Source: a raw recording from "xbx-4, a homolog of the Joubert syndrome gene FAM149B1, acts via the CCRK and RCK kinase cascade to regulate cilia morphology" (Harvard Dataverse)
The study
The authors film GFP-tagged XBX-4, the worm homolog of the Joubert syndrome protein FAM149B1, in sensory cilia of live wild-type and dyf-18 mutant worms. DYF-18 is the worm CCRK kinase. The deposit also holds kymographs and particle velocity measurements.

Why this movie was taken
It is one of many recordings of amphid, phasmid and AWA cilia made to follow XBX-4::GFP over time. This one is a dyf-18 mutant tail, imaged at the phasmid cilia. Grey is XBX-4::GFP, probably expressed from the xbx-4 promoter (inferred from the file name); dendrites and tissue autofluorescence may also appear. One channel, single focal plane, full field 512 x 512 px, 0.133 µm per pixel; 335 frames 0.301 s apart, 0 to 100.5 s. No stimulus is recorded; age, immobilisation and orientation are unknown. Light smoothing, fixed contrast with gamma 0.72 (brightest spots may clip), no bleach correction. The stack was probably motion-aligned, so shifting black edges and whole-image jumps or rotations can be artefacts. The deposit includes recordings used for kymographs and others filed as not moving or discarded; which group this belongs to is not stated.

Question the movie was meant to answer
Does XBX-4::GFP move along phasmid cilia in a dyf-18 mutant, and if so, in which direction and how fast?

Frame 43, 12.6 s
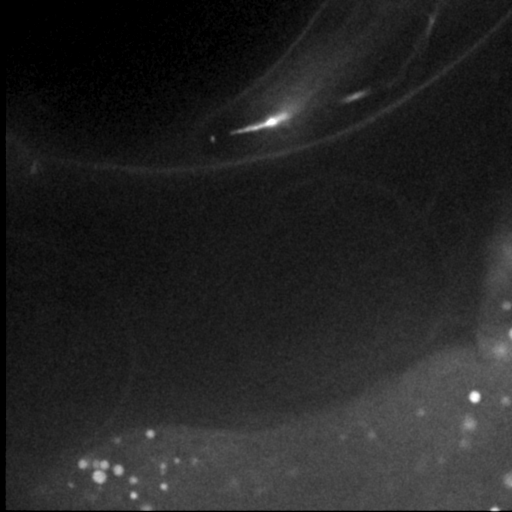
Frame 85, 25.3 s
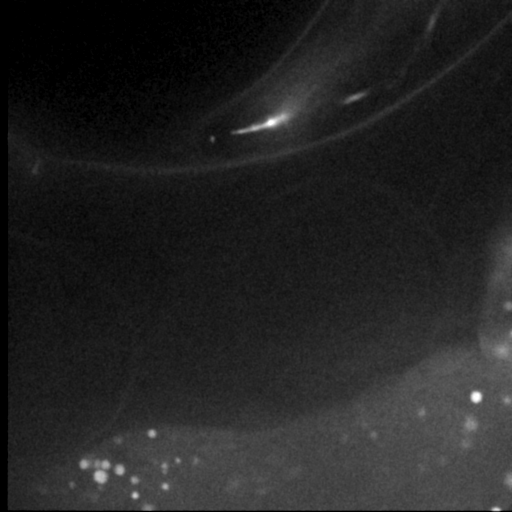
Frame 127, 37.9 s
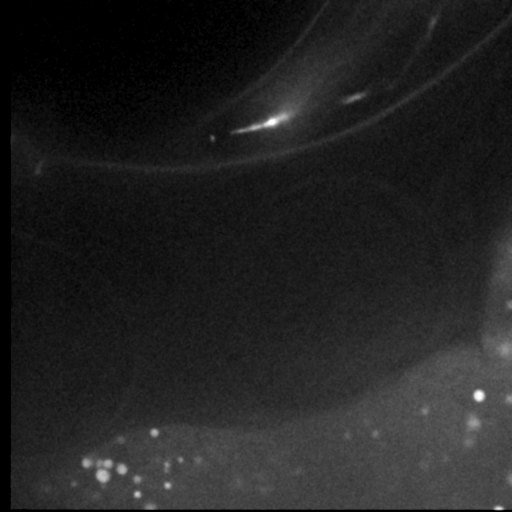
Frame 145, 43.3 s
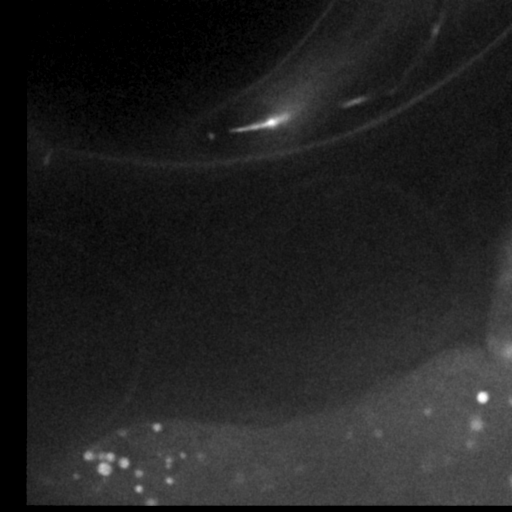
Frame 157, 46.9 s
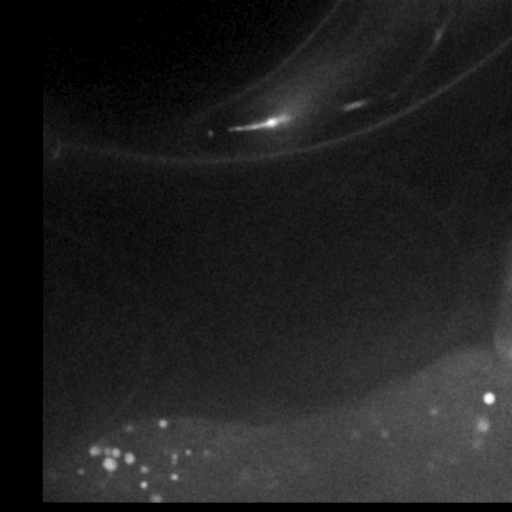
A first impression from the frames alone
Two outward XBX-4 trains may share one speed profile: slow near the pool, faster beyond about 2.3 to 2.5 µm. The notes treat the enrichment at 29 to 37 s (1.4 to 2.2 µm) and the one at 37.5 to 43 s (2.3 to 3.5 µm) separately, but the second starts where and when the first ends. They are probably one train followed for about 14 s. It would move at about 0.10 to 0.13 µm/s, then at about 0.2 to 0.3 µm/s. The 12 to 25 s train does the same: 1.4 to 2.5 µm slowly, then to about 4 µm at nearer 0.3 µm/s. The 57.5 s train first becomes visible at 2.4 µm. A speed change at a fixed place suggests a structural boundary, such as the end of the transition zone or a change of motor set, so the pool would not itself mark that boundary. The 3 to 12 s train, recorded as roughly steady near 0.2 µm/s, fits less well. The steep brightness gradient beside the pool could also make trains look slower there. Positions come from the notes; the contact sheets cannot resolve the trains.

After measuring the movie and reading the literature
Some XBX-4 trains start slowly, then speed up
In worm tail cilia lacking the kinase DYF-18, 3 of 9 hand-picked moving clusters of the ciliary protein XBX-4 sped up about two- to three-fold beyond roughly 2 to 3 micrometres from the bright pool, as known transport trains do after passing the gate at the cilium base, but 2 of the 9 slowed down, so no shared speed profile is shown.

What fails first: the idea that the trains share one speed profile. In this movie 2 of 5 tracks speed up beyond what simulated constant-speed trains give, one is inconclusive, and two slow down. Adding dyf-18_189 and dyf-18_150, the count is 3 of 9 speeding up, 4 inconclusive, 2 slowing. No transition-zone or motor marker was filmed, and wild type could not be measured.

What is seen: XBX-4 enrichments move outward. Over 0-43 s the outward bias exceeded all 300 undirected surrogates; by 65-100 s it was no longer significant. The 12-25 s train moves at 0.14 then 0.24 µm/s about a 2.35 µm boundary; the joined 28-43 s train at 0.10 then 0.21. Constant-speed trains simulated on the real brightness profile matched these in 2 and 0 of 100 runs, and moving the hand-chosen endpoints changed little. The reader's suspected gradient bias therefore does not explain them. One dyf-18_189 train does the same, 0.14 then 0.39 (0 of 100). The first of these three would not survive correction for nine tests.

Free fits place the change at 2.2-2.7 µm, not one fixed place. The joining is unproven: the 29-37 s enrichment nearly stops at 2.1 µm, its peak then shifts to 2.59 µm within a second, and the link scores like an ordinary path. If it is two trains, the main movie keeps one supported case, and that track does not itself stand out from time-reversed paths (p 0.38).

Could processing have made it? Gamma, gradient and path tracking were tested and are unlikely. A single focal plane would shorten movement along a tilted base and could look like slow speed there; alignment residue and selection of tracks by eye also remain. Frames were not averaged in this movie.

The likeliest biology (0.45) is ordinary train entry. In wild-type phasmid cilia, kinesin-II rises from about 100 to 350 nm/s across the transition zone, then accelerates after about 1 µm (PMC11043347, the nearest paper opened); IFT-A, IFT-B and BBSome agree. If the dim waist near 1.5 µm is the base, the change falls near the expected end of the transition zone, but that is inference. Train-to-train variation with pauses (0.30) remains a serious rival.

The deposit holds the authors' kymographs and velocities; their paper could not be read. What is left as new is narrow: some XBX-4 trains in two dyf-18 animals start slowly and speed up. The cause, the boundary and any role of DYF-18 are untested.

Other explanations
1. Train-to-train variation and pauses without a fixed boundary (0.30). For: opposite changes at 47 and 57.5 s, 4 of 9 inconclusive, C's near-stall at 2.1 µm. Against: three tracks exceed constant-speed simulations in the same direction; but a varying-speed train was not simulated.
2. Two enrichments, or trains in two overlapping PHA/PHB cilia, read as one (0.15). For: weak link in C; paired offset cilia visible in dyf-18_189 and _150. Against: B and the 189 62 s track have no such jump.
3. Measurement bias (0.10). Seen as unlikely from gradient, display gamma or path tracking: simulated constant-speed trains on the real brightness profile give median ratios 0.94-1.16. Not excluded: a single focal plane projecting a tilted or curved cilium shortens near-pool movement and would look like slower speed there; alignment residue; choice of tracks by eye. A tilt should affect all trains of one cilium alike, which the 47 and 57.5 s tracks contradict unless the focus change altered it.

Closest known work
Nearest: PMC11043347 (passages read). Same cilia; kinesin-II speed rises from about 100 to 350 nm/s across the transition zone and substantially after about 1 µm; trains accelerate as OSM-3 replaces kinesin-II. Differs: single molecules, wild type or kap-1/mksr-1; not XBX-4 or dyf-18.
PMC11970479 (passages read): IFT-A, IFT-B and BBSome share that profile, about 0.4 µm/s in the transition zone, steeply faster after about 1.1 µm. Same differences.
PMC9300729 (passages read): OCR-2 cargo crosses the transition zone much as kinesin-II does; not XBX-4.
PMC9391949 (passages read): XBX-4 regulates DYF-18; cites Burghoorn 2007 and Yi 2018 on DYF-5/MAK and CCRK control of kinesin-2 speed; neither was found by search or opened.
PMC13126320 (passages read): xbx-4 behaviour; no transport data in those passages.
Left as new: only that some XBX-4 trains in dyf-18 cilia show this slow-then-fast course.

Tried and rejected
Tip-edge registration: noisier than pool registration (0.69 against 0.19 px), same kymograph. Cross-correlation speeds: over 0-43 s lags per 0.5 µm shorten outward overall (about 4.2-4.5 s at 1.8 µm, 0.9 s at 3.4 µm), but not smoothly (for example 2.1 s at 2.2 µm, 2.7 s at 2.6 µm), and in 0-18 s alone they lengthen again beyond 3.4 µm; short lags near the tip may be common flicker. In dyf-18_150 they show no trend, and in wild type peaks were about 0.1-0.3, unusable. Fits to C1 and C2 alone are affected by fixed endpoints. With no train injected, the path finder itself gives far/near ratios from 0.15 to 6.5, so a ratio alone proves nothing without a real train. The time-reversed null keeps real signal, so it is conservative.

